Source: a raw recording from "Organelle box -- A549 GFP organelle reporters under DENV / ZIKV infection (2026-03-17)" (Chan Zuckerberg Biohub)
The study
Live human lung adenocarcinoma A549 cells, each well carrying one GFP-tagged organelle marker, were filmed with dengue virus, with Zika virus, or uninfected in two replicate wells. The collection allows organelle markers to be compared across these conditions over time.

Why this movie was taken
It is one of 9 fields from dengue well C5, not chosen for what it shows, and may be uneventful. Left: GFP-tagged G3BP1, a marker for stress granules, as a maximum projection that may not span the cells' whole depth (gamma 0.7, fixed contrast; brightest parts can saturate). Right: label-free phase of the same field, one plane, reconstructed from brightfield. Spinning-disk confocal; 0.353 µm per pixel, each panel about 210 µm wide. Only 5 frames: 0, 6, 12, 18 and 24 h after the first. Filming began a few hours after virus was added; exact delay and dose are not given. No channel reports which cells are infected. Cells can move, divide or detach unseen between frames. Bleaching, drift and focus are uncorrected. Fields of one well may overlap and are not independent replicates.

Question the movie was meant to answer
Does the distribution or brightness of G3BP1, or the cells' number or shape, change over 24 h in the dengue well, and if so when and in which cells?

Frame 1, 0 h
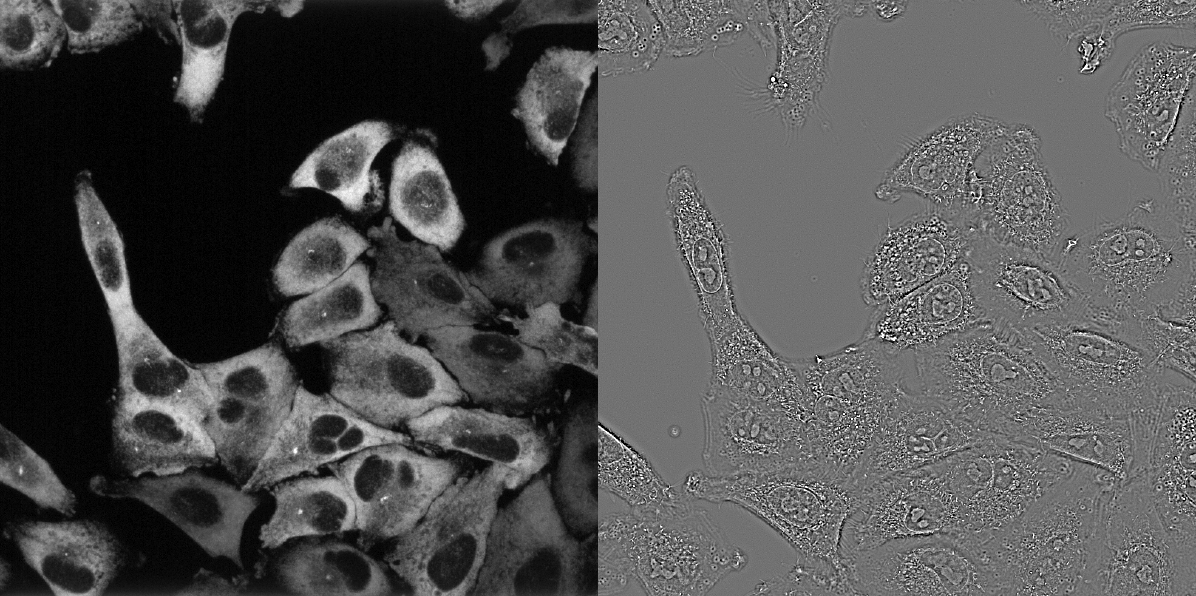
G3BP1 is an RNA-binding protein that normally stays dissolved in the cytoplasm. When stress stalls translation, for example when PKR senses viral double-stranded RNA and eIF2α is phosphorylated, mRNA released from ribosomes lets G3BP1 condense into stress granules. Dengue virus replicates on remodelled ER membranes, and other work shows that it often suppresses stress granules (PMC5225315). Its subgenomic RNA also binds G3BP1, though the effect shown for that is poorer translation of interferon-stimulated mRNAs (PMC4081823). The experiment therefore asks whether these A549 cells form granules, keep G3BP1 dispersed, or change in number or shape.

At this first time point the cells look largely unstressed. G3BP1 fills the cytoplasm smoothly and is mostly excluded from nuclei, with no cell showing the many scattered foci of a classic stress-granule response. Its level varies between neighbours, probably from differing tag expression and cell thickness. Several cells carry one or a few tiny bright specks, often close to the nucleus. In a few cells at the colony edge, these sit in a dimmer zone beside or over the nucleus, perhaps a membrane-rich Golgi or ER region that excludes cytosol. The specks are too sparse to call stress granules, and cells in uninfected wells carry them too.

The cells are spread and attached, with intact nuclei and nucleoli in phase, and they border open substrate. Which of them are infected cannot be told.

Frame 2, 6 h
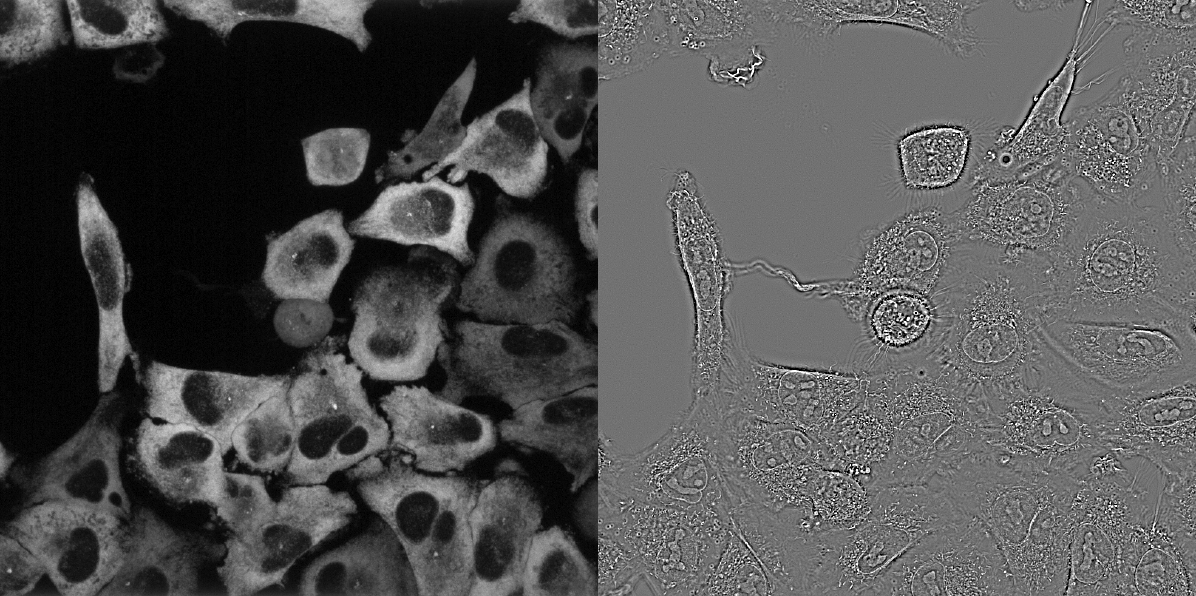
G3BP1 remains dissolved in the cytoplasm and no cell has formed a field of stress granules, so 6 h on there is no visible sign of a broad translational-arrest response. This fits cells not yet infected, early infection, or viral suppression of granules, and the frames cannot separate these. The sparse specks persist. In edge cells they now lie in a dimmer zone clearly beside the darker nucleus, which strengthens the idea of a Golgi or centrosomal region.

The main change is in cell arrangement and shape. Edge cells have moved and reshaped enough that many cannot be matched across the gap. One cell has rounded up, with G3BP1 spread almost throughout except for a small central dark patch. It is probably in mitosis, its nuclear envelope dissolved and its chromosomes excluding the protein, as in similar rounded cells of an uninfected well, though detachment or early death could also round it. A compact, isolated cell nearby, fringed by fine retraction fibres, also lacks a clearly G3BP1-free nucleus. It may be entering or leaving division, or simply thick and respreading. Most neighbours stay spread, so there is no general cytopathic effect.

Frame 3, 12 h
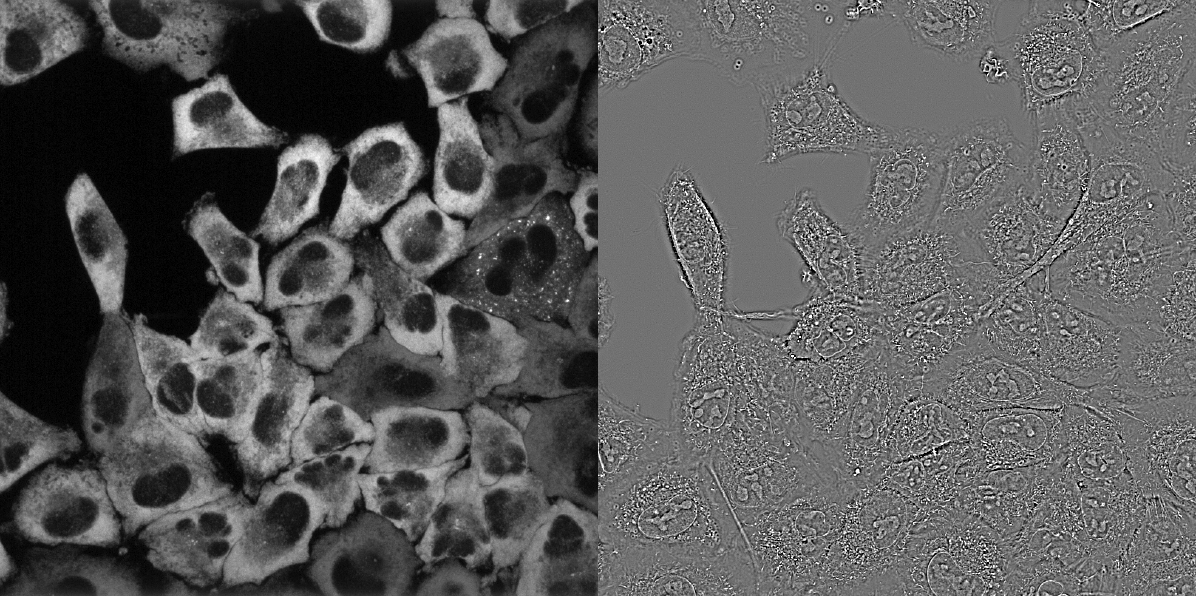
One cell has now condensed G3BP1 into dozens of bright foci scattered through its cytoplasm, the first pattern here that looks like a true RNA-granule response. Stalled translation may have released mRNA onto which G3BP1 assembles, and PKR sensing dengue RNA could cause that, but so could unrelated stress; this cell's infection is unknown. Nor is a canonical stress granule the only candidate: in other work, A549 cells given double-stranded RNA activate RNase L and form small, round G3BP1 bodies independently of PKR (PMC7008361), and the many small foci here would fit those as well. The cytosol between the foci is dim, yet nearby cells without foci are dim too, so depletion into granules cannot be separated from low expression. The cell is still spread and attached in phase.

Its neighbours keep G3BP1 dissolved, with only sparse specks, so the response is confined to single cells, as might be expected if infection or its sensing is uneven.

Meanwhile the colony has filled much of the open substrate with more, smaller cells, through migration and probably division. The rounded cell is no longer visible; whether it divided, respread or detached went unseen. Widespread cell loss is not apparent.

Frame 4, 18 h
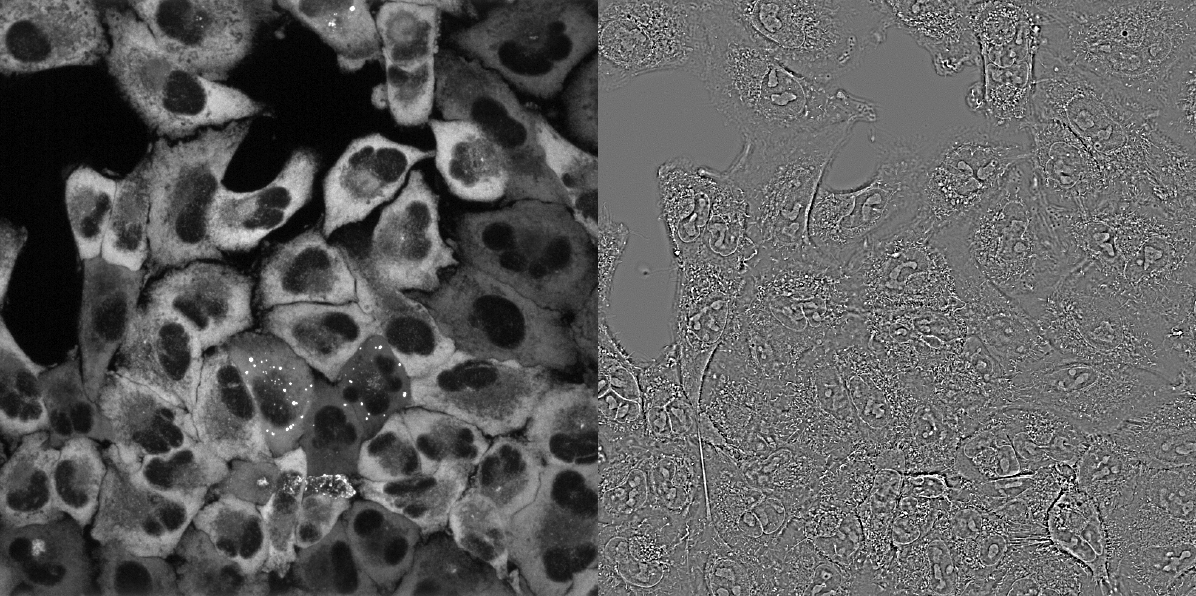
More cells have now condensed G3BP1, yet the response remains a minority one. Two adjoining cells in the colony interior carry scattered bright, round foci, fewer and brighter than those of the 12 h cell and only slightly larger. These are different cells, so growth or fusion of granules cannot be inferred. Stress granules and the RNase L-dependent bodies both remain possible. A cell at the field's upper edge also has bright foci. The two neighbours may be sisters or share a local infection, but neither can be shown.

Where the 12 h responder lay there is now a similarly dim, spread cell with a nucleus in several lobes and no foci. It is probably the same cell, its granules dissolved as translation resumed, like the cycling granules described in hepatitis C infection (PMC4996823), though six unseen hours leave a swap possible.

A second change begins at the colony edge: in a few cells the dim zone beside the nucleus now has a faintly brighter G3BP1 centre, as if the protein were starting to collect there. Two other cells hold tight clusters, one over or beside a nucleus, that look unlike dispersed granules. One small, compact cell is packed with coarse, bright G3BP1 and may be shrinking and dying; a shrunken cell in an uninfected well shows similar foci, so this need not report infection. Most cells keep G3BP1 dissolved and remain spread as the colony closes its gaps, so there is no general cytopathic effect.

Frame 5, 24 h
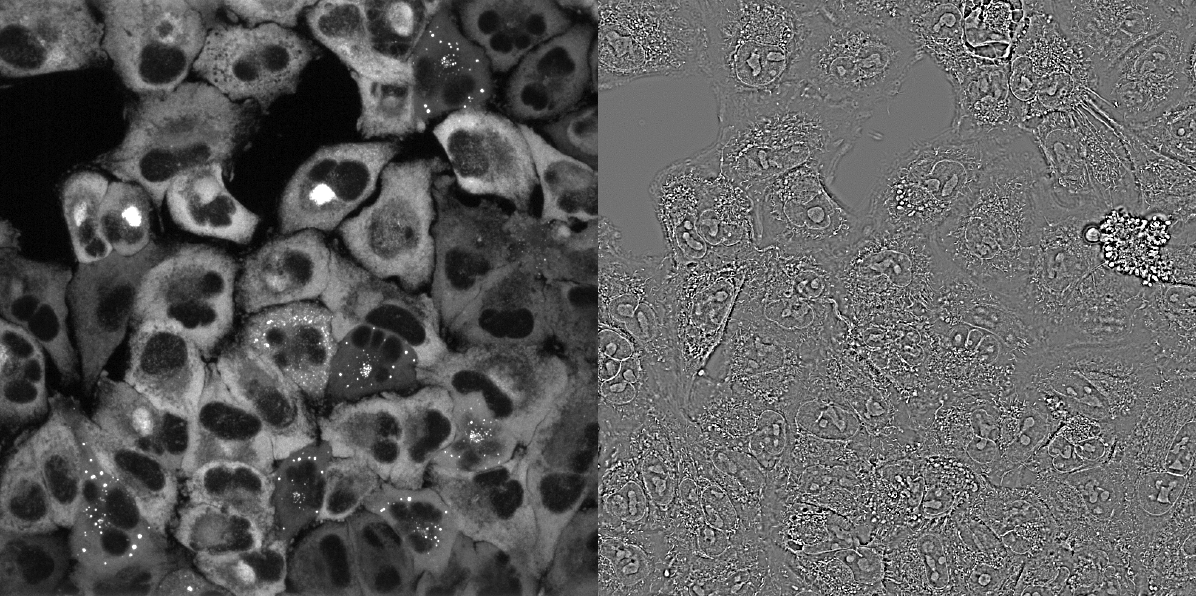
G3BP1 has left the dissolved state in many more cells, in two distinct patterns. About seven cells now carry scattered bright foci, against three at 18 h, many with dim cytosol. They fit stress granules that follow stalled translation, or RNase L-dependent bodies. The dimmer cell of the 18 h interior pair probably persists with its peripheral granules, and the fine cluster near its nucleus, faint at 18 h, is now bright.

The second pattern has matured from the faint centres seen at 18 h. About seven cells now hold one large G3BP1 mass beside the nucleus, two of them saturated and about 6–7 µm across. Several are the same edge cells as at 18 h, and in one the mass is cupped by an indented nucleus. This is probably G3BP1 recruited to a remodelled ER or viral RNA compartment: it colocalises with viral RNA in dengue-infected Huh7 cells (PMC4081823), and other flaviviruses draw it to replication sites (PMC11962251). An aggresome is possible. My Golgi reading of that zone is now less certain.

At the upper edge, a mass-bearing cell has G3BP1-poor spaces crossed by thin strands and a sharp outline in phase, as if vacuolating. A blebbed, granular clump with no matching bright G3BP1 may be a dead cell's remains; it lies where the dim, lobed cell stood at 18 h, but whether it is that cell is unknown. The compact bright cell is no longer visible. Most cells remain spread. Infection is a likely cause, since three fields from two uninfected wells show neither masses nor scattered granules at 24 h while another dengue field shows both, but which cells are infected is still unreported.

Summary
G3BP1 normally stays dissolved in the cytoplasm. When translation stalls, for example after PKR senses viral RNA, mRNA released from ribosomes lets it condense into stress granules; in other work, dengue often blunts this (PMC5225315), and A549 cells sensing double-stranded RNA instead form small RNase L-dependent G3BP1 bodies (PMC7008361). At 0 and 6 h every cell kept G3BP1 dispersed, apart from sparse specks that uninfected cells share. At 12 h one spread cell held dozens of scattered foci, and at 18 h three did, two of them adjoining. A similar dim cell without foci stood in the 12 h responder's place at 18 h, so its granules probably dissolved.

At 18 h a few edge cells gained a faintly brighter centre in the zone beside the nucleus. By 24 h about seven cells carried scattered foci, and about seven held a single large mass in that zone, probably G3BP1 drawn to remodelled ER or viral RNA, or an aggresome. Meanwhile the colony spread from about 58% to 91% of the field, by migration and probably division. One cell rounded at 6 h, probably in mitosis; a compact bright cell at 18 h may have been dying, and one clump at 24 h may be a dead cell.

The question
Partly. G3BP1 distribution clearly changes, but only in a minority of cells: scattered foci appear in one cell at 12 h, three at 18 h and about seven at 24 h, while juxtanuclear masses are hinted at by 18 h and become conspicuous at 24 h, several in cells bordering open substrate. Brightness rises locally in these condensates; mean signal over cell-covered area stays nearly level, and saturation, projection and unequal expression prevent finer measurement. Cells become more numerous and crowded without widespread rounding or loss, but uninfected fields fill in similarly. Three fields from two uninfected wells show neither masses nor scattered granules in spread cells at 24 h (one shrunken cell had foci at 18 h); a second dengue field shows both patterns, and a Zika field shows granules without comparably bright masses. Dengue is therefore the likely cause of the condensates, though this is one dengue well, no signal reports infected cells, and six-hour gaps hide onset and reversal.

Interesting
1. Masses and scattered granules mostly occupy different cells at 24 h, masses in brighter cells and granules often in dimmer ones. In the other dengue field, however, one cell at 18 h carried a mass and many small foci together, so the two are not exclusive. They could be different infection stages, or G3BP1 dose could set the form; the cause is a guess. Test by staining dsRNA, capsid, eIF3, phospho-eIF2α and vimentin, with RNase L-knockout and endogenously tagged cells.

2. Lobed or multipart nuclei are already present at 0 h and are common in uninfected fields too, so they are probably a trait of these cells rather than a response to dengue. Some curve around a mass, which may simply fill an existing notch. I am sure of the shapes, not of any increase. Test with DNA, lamin and ER markers at matched density.

3. Responders are scattered, yet two adjoined at 18 h, and one of that pair probably kept granules to 24 h while the 12 h responder probably lost them. In the Zika field one large binucleate cell held granules at both 18 and 24 h. This could mean local spread, shared lineage, or granules that persist in some cells and cycle in others; confidence is low. Test with an infection reporter, nuclear tracking and imaging every 10 minutes.

